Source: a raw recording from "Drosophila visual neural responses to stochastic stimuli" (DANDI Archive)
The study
The authors image neurons of the motion-detection circuit in the optic lobe of living fruit flies viewing visual stimuli. They alter ion channel expression in single cell types to ask how the timing of excitatory and inhibitory inputs sets the speed tuning of the direction-selective T4 and T5 cells.

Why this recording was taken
It is one of many, from a female control fly with no manipulation listed; other flies in the set have RNAi against the calcium channel cacophony in Tm3. Axons of Tm3, an excitatory medulla input to T4, carry GCaMP6f (brighter when calcium rises). One two-photon fluorescence panel in grey. The clip is a 59.69 s excerpt from a longer session: 195 frames, each averaging 4 raw frames, about 0.31 s apart, using the stated 13 Hz rate (the series header says 3 Hz, taken to be an error). Averaging hides faster changes. Frames are lightly smoothed, appear already motion-corrected (black margins or jumps possible) and have one fixed contrast; bleaching is not corrected. Scale, orientation and the stimulus during this clip are not recorded. Horizontal stripes or uniform flicker are probably stray stimulus light. The clip was not chosen for its content and may be uneventful.

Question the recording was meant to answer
How does calcium in Tm3 axons vary over time during visual stimulation in a control fly, and where?

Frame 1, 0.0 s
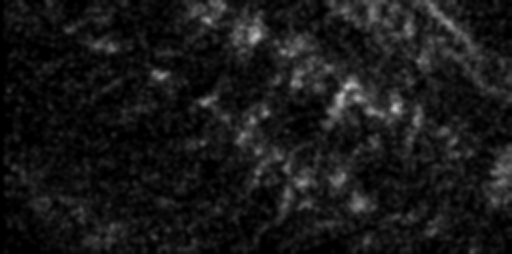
Tm3 cells are columnar neurons of the fly's ON motion pathway, repeated across the medulla so that neighbouring cells sample neighbouring points in visual space. From other work, photoreceptor signals reach Tm3 largely through L1, whose glutamate release falls when light increases. Lifting glutamatergic inhibition helps Tm3 depolarise, although GABAergic inhibition and more than one synapse also shape its ON response (PMC6845231). Voltage-gated calcium channels, probably including cacophony, then admit calcium at its terminals. The resulting acetylcholine release excites T4 dendrites in medulla layer M10 (PMC5435463), and Tm3 axons continue to the lobula. T4 compares such fast excitation with differently timed inputs, so how quickly Tm3 calcium rises and falls helps set the speed T4 prefers. This control fly, with cacophony presumably intact, shows the normal signal against which knockdown can be judged.

At this moment GCaMP6f is detectable in scattered varicosities and short, beaded stretches of neurite, most strongly in an arched process and a compact swelling beside it, while much of the neuropil between them is dim. The swellings are probably synaptic boutons cut by a thin optical plane, but the layer cannot be identified. One frame cannot separate high calcium from more indicator or better focus, so these sites are a baseline, and which ones are active must come from later changes.

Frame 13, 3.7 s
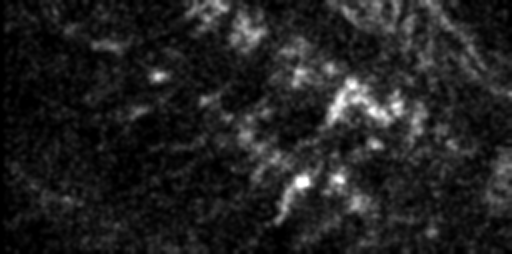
Calcium rises twice across several Tm3 axons in quick succession. One lower bouton, at the end of a short, thin process, brightens by 2.5 s, and by 2.8 s the arch, the swelling beside it and other boutons have followed. This first rise has cleared by 3.4 s, apart from a little left in the leading bouton. At 3.7 s the same sites brighten again within a single 0.3 s step, the arch to about its 2.8 s level and the lower boutons well above it. The oblique fibre stays unchanged and the tissue-edge patch gains only slightly, which argues against a simple rise in light or detector gain. A small focal shift remains possible, since some of the fine structure near that fibre has changed appearance.

Rises this fast fit depolarisation opening calcium channels in the terminals, perhaps as light increments reached several columns together. The first pulse shows that most of the calcium signal can come and go within about 0.6 s. The lower bouton's lead is only one frame, so a separate input for its column is a guess, as the stimulus is unrecorded. Whether the second pulse also decays will test whether it is another short transient or the start of something longer.

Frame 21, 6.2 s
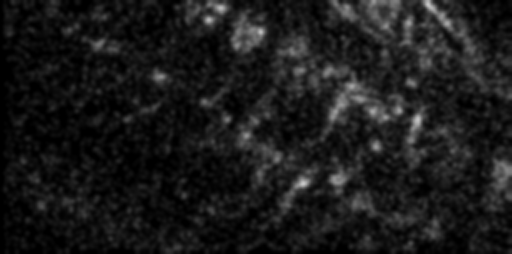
The calcium rise in the Tm3 axons is now reversing, so it looks like a transient. The arch and the swelling beside it stay high at 4.0 s, lose much of their signal by 4.6 s and, after an uneven partial rebound, are dim at 6.2 s. The two boutons below them also end dimmer, whereas the rounded patch of neuropil and the oblique fibre persist, so bleaching or a general loss of light is unlikely to explain the fall.

Calcium channels probably closed as the terminals repolarised, leaving buffers, pumps and exchangers to clear the calcium. GCaMP6f takes a few tenths of a second to dim, so the calcium itself may have fallen faster than the signal.

The bouton on the thin process brightens again at 5.8 s with little change in the arch, hinting at separate column inputs. This lasts one frame, however, and the arch's shifting outline suggests that small focus changes add flicker.

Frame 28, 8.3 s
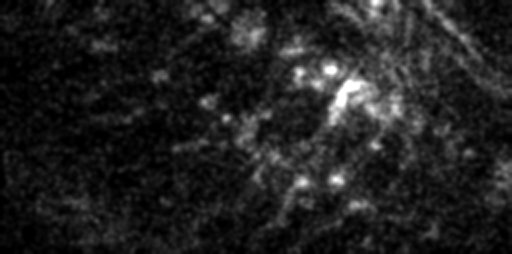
Calcium rises again in the Tm3 axons in two pulses, the first broad and the second local. At 7.1–7.4 s the arch, the limb and swelling beyond its bend and one lower bouton come close to the level of the 4.0 s peak, and small boutons farther off brighten too. The arch has partly fallen back by 7.7 s. It then climbs again at 8.0 s and jumps at 8.3 s, together with a group of small boutons on the other side of its bend, toward the rounded patch. The last rise takes about 0.6 s, so these terminals can evidently be recruited again before their calcium has fully cleared.

The second pulse is more local: the limb and swelling beyond the bend and the lower boutons stay at or below their 7.1–7.4 s levels, and the rounded patch and oblique fibre gain little. Adjacent columns may have been driven by a local light increment, opening their calcium channels, but this is a guess. The short upright process beside the swelling fades meanwhile, which suggests that some focal drift contributes to the pattern.

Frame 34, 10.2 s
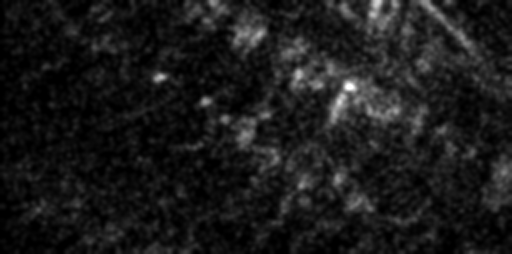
The local Tm3 calcium response peaks and then decays, less abruptly than the first large transient. The arched process and the small boutons between its bend and the rounded patch stay high through 8.9 s, so calcium entry probably continued, or recurred faster than the averaged frames can resolve. The largest of these boutons then loses most of its signal by 9.5 s, while the arch dims more gradually and its bend is still bright at 10.2 s. The rounded patch and oblique fibre persist, which again argues against bleaching or a general loss of light.

The two lower boutons, and the limb and swelling beyond the bend, are already weakening while the arch is near its peak, so their drive may have ended sooner. Column inputs with different timing could explain this, as could differences in calcium load, buffering and extrusion between terminals. Slight focal changes may also contribute. The longer peak suggests that response duration is not fixed, perhaps following the stimulus, which is unrecorded.

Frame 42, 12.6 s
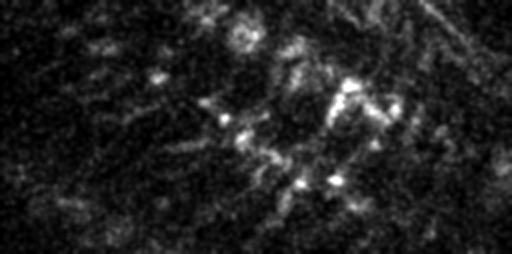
Calcium in the Tm3 axons first finishes clearing, then probably rises abruptly across many terminals at once. The bend of the arch holds its signal to 10.5 s, after its shaft has begun to dim, and loses its bright spot by 11.1 s. The two lower boutons and the cluster beyond the bend recover slightly at 11.4 s, but this fades, and most sites are low at 12.3 s.

By 12.6 s the arch, the cluster, the lower boutons and a chain of boutons leading toward them all brighten within about 0.3 s. This is the broadest rise so far, and fits a shared depolarisation opening calcium channels across several columns, perhaps driven by a widespread light increment.

The oblique fibre and tissue-edge patch do not brighten, so a general light increase is unlikely. However, the rounded patch brightens modestly and fine neurites appear more sharply, so better focus may exaggerate the response. With only one frame so far, persistence and decay are the next test.

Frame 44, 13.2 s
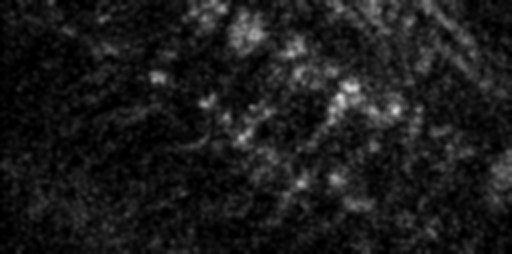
The broad calcium rise in the Tm3 axons is brief and is already reversing. It outlasts a single frame, since the arch and one of the two lower boutons are still bright at 12.9 s, but the other lower bouton and part of the chain have begun to dim. By 13.2 s the arch, the cluster beyond its bend, the chain and both lower boutons have all lost much of their signal, so this response lacks the sustained peak of the second transient.

Such a short response would fit a brief shared depolarisation, after which calcium channels closed and buffers and pumps cleared the load. The rounded patch and oblique fibre persist, so a general loss of light is unlikely. However, the patch's ring-like outline has filled in, the fibre looks broader and fine neurites have blurred. A focal shift therefore probably steepens the apparent fall, making its speed unreliable as a measure of calcium clearance.

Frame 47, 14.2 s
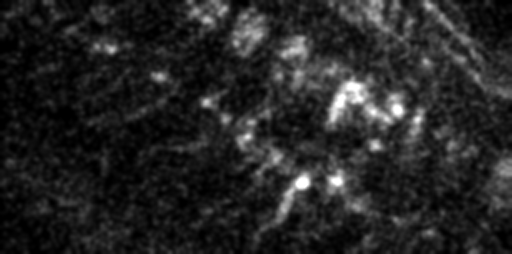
Calcium in the Tm3 axons clears further, then probably surges again within about 0.3 s. The arch and the cluster beyond its bend keep dimming to 13.8 s, so the previous transient had nearly run its course. At 14.2 s the arch, the cluster and both lower boutons brighten together, along with a small bouton between them and the upright process near the cluster. The neurite leading to one lower bouton also lights up, so calcium may rise in the axon shaft as well as in the swellings.

The surge comes about 1.6 s after the last one began, so the terminals can respond strongly again soon after an incomplete recovery. A shared light increment reopening their calcium channels is a plausible cause. The isolated bouton farther off barely changes and the rounded patch gains little, which argues against a uniform light increase. Outlines are sharper, however, so improved focus may inflate the size of the rise.

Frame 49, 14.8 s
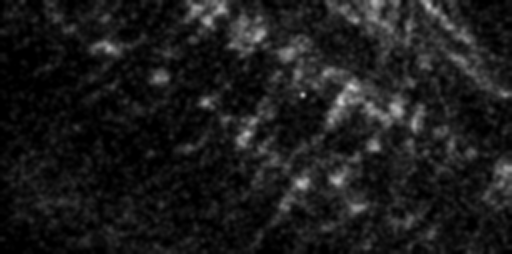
The latest Tm3 calcium surge is already reversing, making it another short transient. The arch and one lower bouton lose much of their signal by 14.5 s, while the other lower bouton and the brightest one in the cluster beyond the bend stay bright until then and fall by 14.8 s. The rounded patch and oblique fibre persist, so a general loss of light is unlikely.

The neurite feeding the longer-lasting bouton dims before the bouton does. A thin shaft has more membrane for its volume, so it may clear calcium faster, while the bouton probably took in more calcium through its channels.

This surge and the previous one both lose most of their signal within about 0.6 s, which fits two brief shared depolarisations, though two events cannot establish a rhythm. A small swelling below the lower boutons brightens slightly as they fade, so focus may still shape these decay times.

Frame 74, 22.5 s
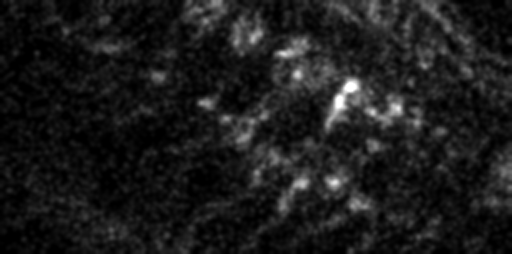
Calcium in the arched Tm3 axon goes from weak, scattered activity to repeated and then prolonged elevation. At first one lower bouton flares several times, most strongly near 15.7 and 16.6 s, while the arch stays moderate, and most terminals are dim at 18.5 s. At 19.1–19.7 s the arch rises steeply with the cluster beyond its bend and both lower boutons. It falls partway by 20.0–20.3 s, rises again at 20.6–20.9 s and dips at 21.2 s. From 21.5 to 22.5 s the arch then stays high in every frame, while the lower boutons are much weaker than in their earlier flares.

The first two rises resemble short shared depolarisations. The last is more local and lasts at least a second, so calcium channels in the arch probably stayed open or reopened faster than the frames resolve, perhaps under continuing light input to one column or a few adjacent ones.

The oblique fibre is dimmer at 21–22 s than at 18 s, so it is not a steady reference here. The plane has probably drifted a little, and sharper focus may exaggerate the arch's rise.

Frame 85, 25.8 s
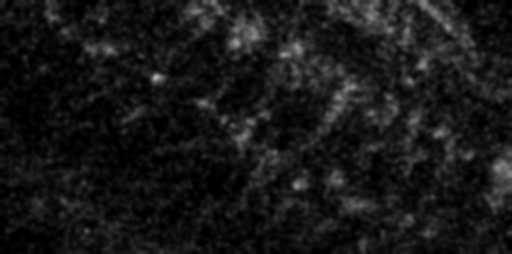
The prolonged calcium rise in the Tm3 arch spreads into a broader, staggered response, which then clears. The arch peaks at 23.1 s, when one lower bouton, the small boutons between its bend and the rounded patch, and the chain of boutons leading away from it also brighten. The arch has lost about half of its excess signal by 23.7 s, yet the bouton at the far end of the chain is then at its brightest; it has dropped by 24.0 s and is dim by 24.6 s.

Because the far bouton is brightest while the arch is falling, later calcium entry there explains its delay better than slow clearance alone, although its last step is a single frame. Neighbouring columns may have been depolarised in sequence, as a moving or patchy light increment would do, but this is a guess.

The arch falls fast, then fades slowly to a faint shaft by 25.8 s, as expected when calcium channels close and pumps and buffers clear the rest. The oblique fibre is clear again and the rounded patch persists, so bleaching is unlikely, though sharper focus at 23.1 s may exaggerate the peak. The isolated bouton stands out at 25.8 s mainly because everything else is dim; its own signal is within its usual scatter.

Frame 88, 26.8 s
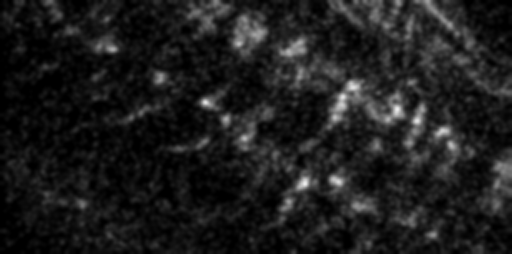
Calcium rises again across many Tm3 terminals at once, after a weak, uneven start. At 26.2 s the boutons beyond the arch's bend, the upright process beside them and one lower bouton with its feeding neurite gain a little signal while the arch stays near its lowest, and the boutons partly fall back by 26.5 s. By 26.8 s the arch, those boutons, both lower boutons, the upright process and the bouton at the far end of the chain brighten together. The pattern resembles the earlier broad surges, but the arch gains only about half as much, so a weaker shared light increment opening calcium channels across columns is plausible.

The isolated bouton is bright at 26.2 and 26.5 s, when the arch is still faint, and falls back as the others peak. That timing fits a column with a different input, and argues against uniform brightening, although its fall is close to its usual frame-to-frame scatter.

The oblique fibre and rounded patch change little at 26.8 s, so better focus is unlikely to account for most of the jump, though it may contribute to the fine neurites that appear away from the arch. With only one frame so far, the rise may be very brief.

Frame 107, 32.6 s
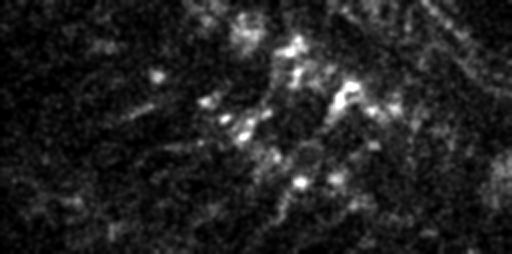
The broad Tm3 surge clears almost at once, then calcium in the arch rises again and stays high for about three seconds while other terminals fluctuate around it. The arch has already lost its extra signal by 27.1 s, though one lower bouton holds on to 27.4 s, and most boutons are dim at 27.7 s. The arch climbs from 29.2 s and stays bright in every frame from 29.5 s. The boutons beyond its bend and the lower boutons peak with it near 29.8 s, then fade by 31.7 s. One of the two sites between the arch and the rounded patch is bright from 29.5 to 31.1 s. By 32.6 s the lower boutons, the chain and both of those sites brighten strongly within 0.3 s.

The arch's calcium channels probably stayed open, or reopened faster than the frames resolve, under prolonged light input to its column. Uneven drive across columns could explain the different timings, and the 32.6 s rise looks like a shared depolarisation added on top.

The rounded patch and isolated bouton gain about half again at 32.6 s, so this event reaches farther than most. The oblique fibre brightens only slightly, which argues against a large rise in light. The upright process nearly vanishes at 30.8–31.4 s and is back by 32.0 s, so the plane probably drifted briefly.

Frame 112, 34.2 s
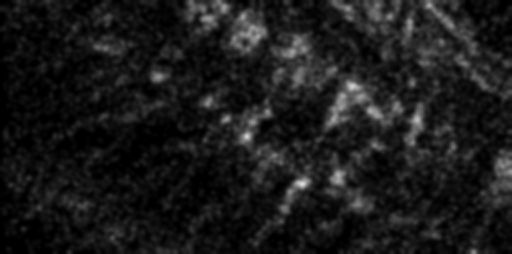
The broad Tm3 calcium response peaks and then clears in two phases, a steep fall followed by a slow decline. At 32.9 s the arch, the chain of boutons and the two sites between the arch and the rounded patch are brighter still, so those sites' rise was not one-frame noise. The rounded patch joins them, reaching nearly twice its resting signal, so calcium may have risen in that neuropil too. The arch loses about 40% of its excess signal by 33.2 s and then fades over about another second, keeping a moderate signal at 34.2 s.

Calcium channels probably closed as the terminals repolarised, with buffers and pumps then removing the remaining load. One lower bouton stays bright through 33.8 s and its feeding neurite remains visible, so its drive may have lasted longer or its calcium cleared more slowly.

The oblique fibre does not brighten at the peak and the tissue-edge fibres stay clear during the fall, arguing against a general change of light in either direction. The upright process shares the 32.9 s rise, and small focal movement may still exaggerate the initial drop.

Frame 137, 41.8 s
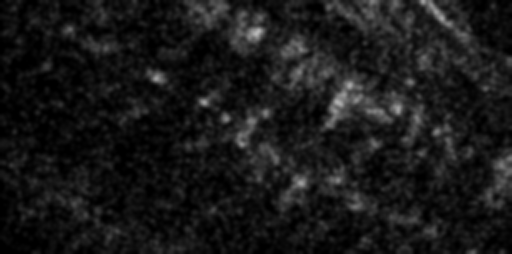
Calcium in the Tm3 axons mostly settles at a low to moderate level, interrupted by one brief, widespread rise. At 36.0 s the arch, the chain, both lower boutons, one lower bouton's feeding neurite and the isolated bouton all brighten within 0.3 s; the arch has fallen back by 36.3 s and the lower bouton by 36.6 s. The arch rises much less than in the strongest surges, so this looks like a short, weaker shared depolarisation. The isolated bouton joins but stays bright to 36.6 s, after the arch has cleared, so its calcium entry probably lasted longer or its clearance is slower.

Smaller changes are more local. The upright process is brightest from 35.1 to 36.0 s and the arch's bend brightens at 39.1 s. The lower bouton with the feeding neurite is bright over 40.3–40.9 s, fading by 41.5 s, while the arch changes only modestly. Separate column inputs could explain this, with noise and focus contributing.

Between these events the arch keeps a low to moderate signal, so entry and removal of calcium may be nearly balanced there, perhaps under weak, continuing drive. The upright process and one tissue-edge fibre weaken by 41.8 s, so the plane may have drifted.

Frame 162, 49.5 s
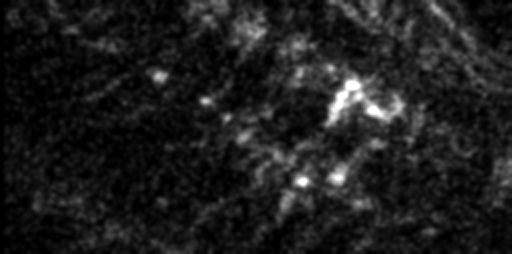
Calcium in the Tm3 terminals surges strongly after a long, quiet stretch. The arch is dim from 42 to 48.3 s and changes little, while the lower boutons only flicker. A small rise comes first: the arch's bend steps up modestly at 48.6 s and one lower bouton brightens at 49.2 s. By 49.5 s, within a single 0.3 s step, the arch, the cluster beyond its bend and both lower boutons are very bright, and a neurite running from one lower bouton toward the cluster lights up as well. A shared depolarisation probably reopened calcium channels across neighbouring columns, and calcium may have risen in the axon shaft too.

The rounded patch and most of the chain gain little, and the tissue-edge patch fades. This rules out uniform brightening, though the fading suggests some focal drift. The isolated bouton brightens moderately, so the event may reach its column weakly. Such a strong late response shows that bleaching or fatigue has not silenced these terminals. The quiet period therefore more likely reflects weak visual drive, although the stimulus is unrecorded.

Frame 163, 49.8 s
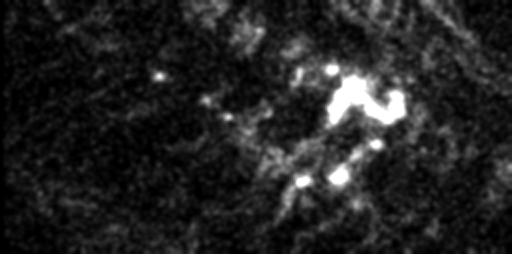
Calcium in the Tm3 terminals is still climbing, so the frame at 49.5 s caught the surge before its peak. Over 0.3 s the arch and the cluster beyond its bend brighten until they merge into one saturated band, the strongest response so far. The display limit hides the true peak and any differences within the band, and GCaMP6f's steep calcium dependence may exaggerate the increase.

Calcium channels probably remain open under continuing depolarisation, admitting calcium faster than pumps and buffers remove it. The response also spreads: a small bouton beside the arch brightens sharply, as do one lower bouton, the neurite running from it toward the cluster and the swelling at that neurite's end. These sites may share an axon or receive the same drive.

The chain leading away gains little, two of its boutons reaching less than half of their rise at 12.6 s even though the arch is brighter now, while the isolated bouton and rounded patch change little from 49.5 s. Recruitment is therefore regional, consistent with stronger drive to some columns, and neither brighter illumination nor focus alone explains it well.

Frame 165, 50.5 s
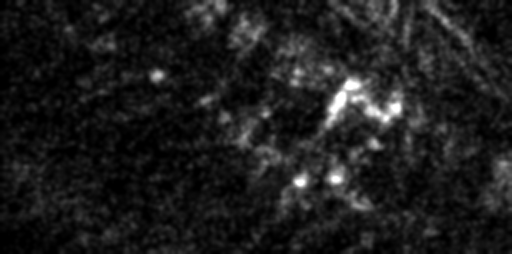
The large Tm3 calcium surge has peaked and is now clearing. Within 0.3 s of the saturated frame, the arch and the cluster beyond its bend separate into individual swellings, and by 50.5 s both are thinner and dimmer. Calcium channels have probably begun to close as the terminals repolarise, letting buffers and pumps overtake entry. Because the peak was clipped, the true initial fall is probably larger than it looks.

Clearance is uneven. The small bouton beside the arch, the neurite running from one lower bouton and the swelling at its end lose most of their signal, while the arch shaft and the cores of both lower boutons stay bright. Small, thin compartments may clear faster, or the bright sites may hold a larger load or still admit calcium.

The isolated bouton and rounded patch persist and the tissue-edge fibres become clearer, so lost light is unlikely, though a slight focal shift may sharpen the decline.

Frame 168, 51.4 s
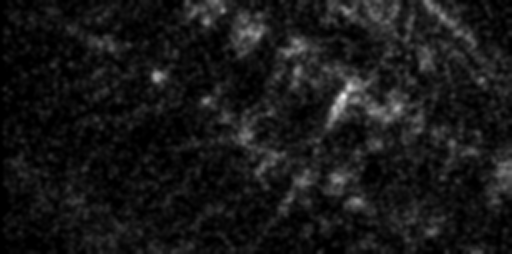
The large Tm3 calcium surge is now mostly cleared, about 1.6 s after its clipped peak. That is slower than the two brief surges, which faded within about 0.6 s, as expected if longer channel opening left a larger load for pumps and buffers.

Sites recover in sequence. The cluster beyond the arch's bend dims by 50.8 s while the arch stays bright. Both lower boutons then fall sharply by 51.1 s, so any calcium entry holding up their bright cores had ended by then. The arch's shaft dims before its bend, which loses its bright spot only by 51.4 s. The bend also outlasted the shaft after the local response at 8.3–8.9 s, but at 14.5 and 33.8 s the bend fell first. The order is therefore not fixed, and probably reflects how long calcium entered each part as well as any difference in load or clearance.

The rounded patch persists and the isolated bouton dims only modestly, so light loss is unlikely. The lower boutons have blurred, however, so a focal shift may exaggerate their final drop.

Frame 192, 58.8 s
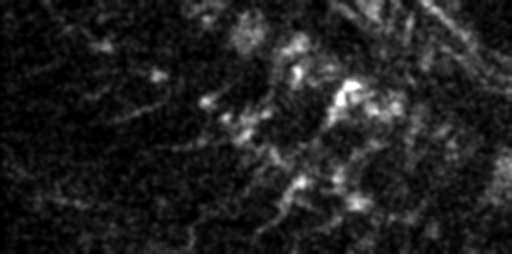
Calcium in the Tm3 terminals finishes clearing, then surges again across many columns. The arch declines unevenly and is dim at 57.5 s. Its bend brightens more than the shaft at 52.6 and 56.3 s, so renewed calcium entry there, as well as slow clearance, could explain why it stayed bright longer after the last surge.

The new rise builds over about 1 s. From 57.8 to 58.5 s one lower bouton, the small swelling below the lower boutons and the arch climb gradually. By 58.8 s the arch has jumped, and the chain, the bouton at its far end and the two sites near the rounded patch have brightened with it. The chain and its far bouton respond at least as strongly as at 49.8 s although the arch is dimmer, so the responding set differs between surges. A wider light increment reopening calcium channels is plausible, and the slower build-up suggests columns recruited at slightly different times.

The rounded patch and isolated bouton do not brighten clearly, and the upright process fades, arguing against uniform brightening. Fine neurites far from the arch also appear. Calcium may have risen in these axons, but sharper focus probably exaggerates the surge.

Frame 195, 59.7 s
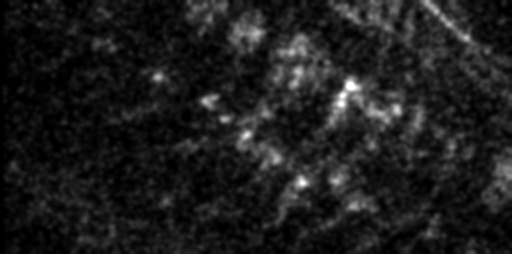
The last broad Tm3 calcium surge peaks and begins to clear, with terminals turning over at different times. At 59.1 s the arch's shaft and one lower bouton brighten further, while the bouton at the far end of the chain and one of the two sites near the rounded patch have begun to fade. The arch stays high to 59.4 s, its bend peaking then, and thins by 59.7 s with the bend again outlasting its shaft. This happened after some earlier surges but not all, so the bend may have received calcium later or for longer this time. The small swelling below the lower boutons has mostly faded, the lower boutons keep a moderate signal and one chain bouton is still bright, so calcium entry has probably not ended in every column.

The rounded patch persists, arguing against lost light. Fine neurites far from the arch fade early, supporting better focus as part of the 58.8 s jump.

Across the clip, Tm3 calcium rises and clears repeatedly, sometimes locally and sometimes across many terminals, but without the stimulus record its response timing cannot be determined.

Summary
Tm3 cells relay light increments to T4. From other work, light relieves inhibition downstream of L1, with GABAergic inhibition also shaping the response (PMC6845231); Tm3 depolarises, calcium enters its terminals and acetylcholine is released. In this control fly, Tm3 calcium repeatedly rose and cleared. A brief rise at 2.8 s preceded a larger transient at 3.7–4.0 s. A broad rise at 7.1–7.4 s led into a local one that peaked at 8.3–8.9 s. Two broad surges (12.6 and 14.2 s) lost most of their signal within about 0.6 s. The arch rose repeatedly from 19.1 s and stayed high from 21.5 s until a staggered response at 23.1–23.7 s. After a weak rise at 26.8 s it was high from 29.5 to about 33.2 s, with a broad surge on top at 32.6–32.9 s. Calcium then stayed low to moderate, apart from a brief broad rise at 36.0 s, until the strongest surge at 49.5–49.8 s, which took about 1.6 s to clear mostly. Another built over 57.8–58.8 s and was declining unevenly at the end. Channel opening followed by buffering and extrusion probably explains these cycles. The nearly steady oblique fibre argues against global light changes, but focal drift affected some sizes and timings.

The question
The movie answers this partly. Calcium varied as irregular transients, often rising within 0.3–0.6 s and falling over about 0.6 to more than 1.6 s, with some plateaus of one to three seconds. It varied most in the arch, the cluster beyond its bend and the two lower boutons, and less consistently in the chain. The rounded patch varied less, though it nearly doubled at 32.9 s. Comparing 12.6 and 49.5 s with 25.8 s shows this best; 49.8–51.4 s shows one decay. Without the stimulus record, latency and speed tuning cannot be measured, nor can driven and spontaneous activity be separated. The layer is unidentified, and one control fly cannot show cacophony's effect.

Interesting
1. The arch's bend and shaft often cleared at different times: the bend outlasted the shaft at 10.2–10.5, 51.1 and 59.7 s, but fell first at 14.5 and 33.8 s. Calcium entry may last differently in the two parts, which could belong to different cells. Confidence is moderate for the difference, low for the cause. Faster imaging of singly labelled Tm3 cells, with a calcium-independent red marker to track focus, would test this.

2. Different terminals joined different surges: the chain was bright at 12.6 and 32.9 s but gained little at 49.8 s, when the arch was brightest. The isolated bouton hardly followed the arch over the clip, and was bright at 26.2 s while the arch was faint. Columns may receive different inputs. Confidence is moderate. Mapping each bouton's receptive field, then recording in darkness, would separate visual drive from spontaneous activity.

3. Thin neurites near the lower boutons brightened with them at 14.2 and 49.8 s. Calcium may enter axon shafts or diffuse from boutons. Confidence is low because focus varied. Fast line scans along one axon, with voltage imaging and local channel tagging, could distinguish these.

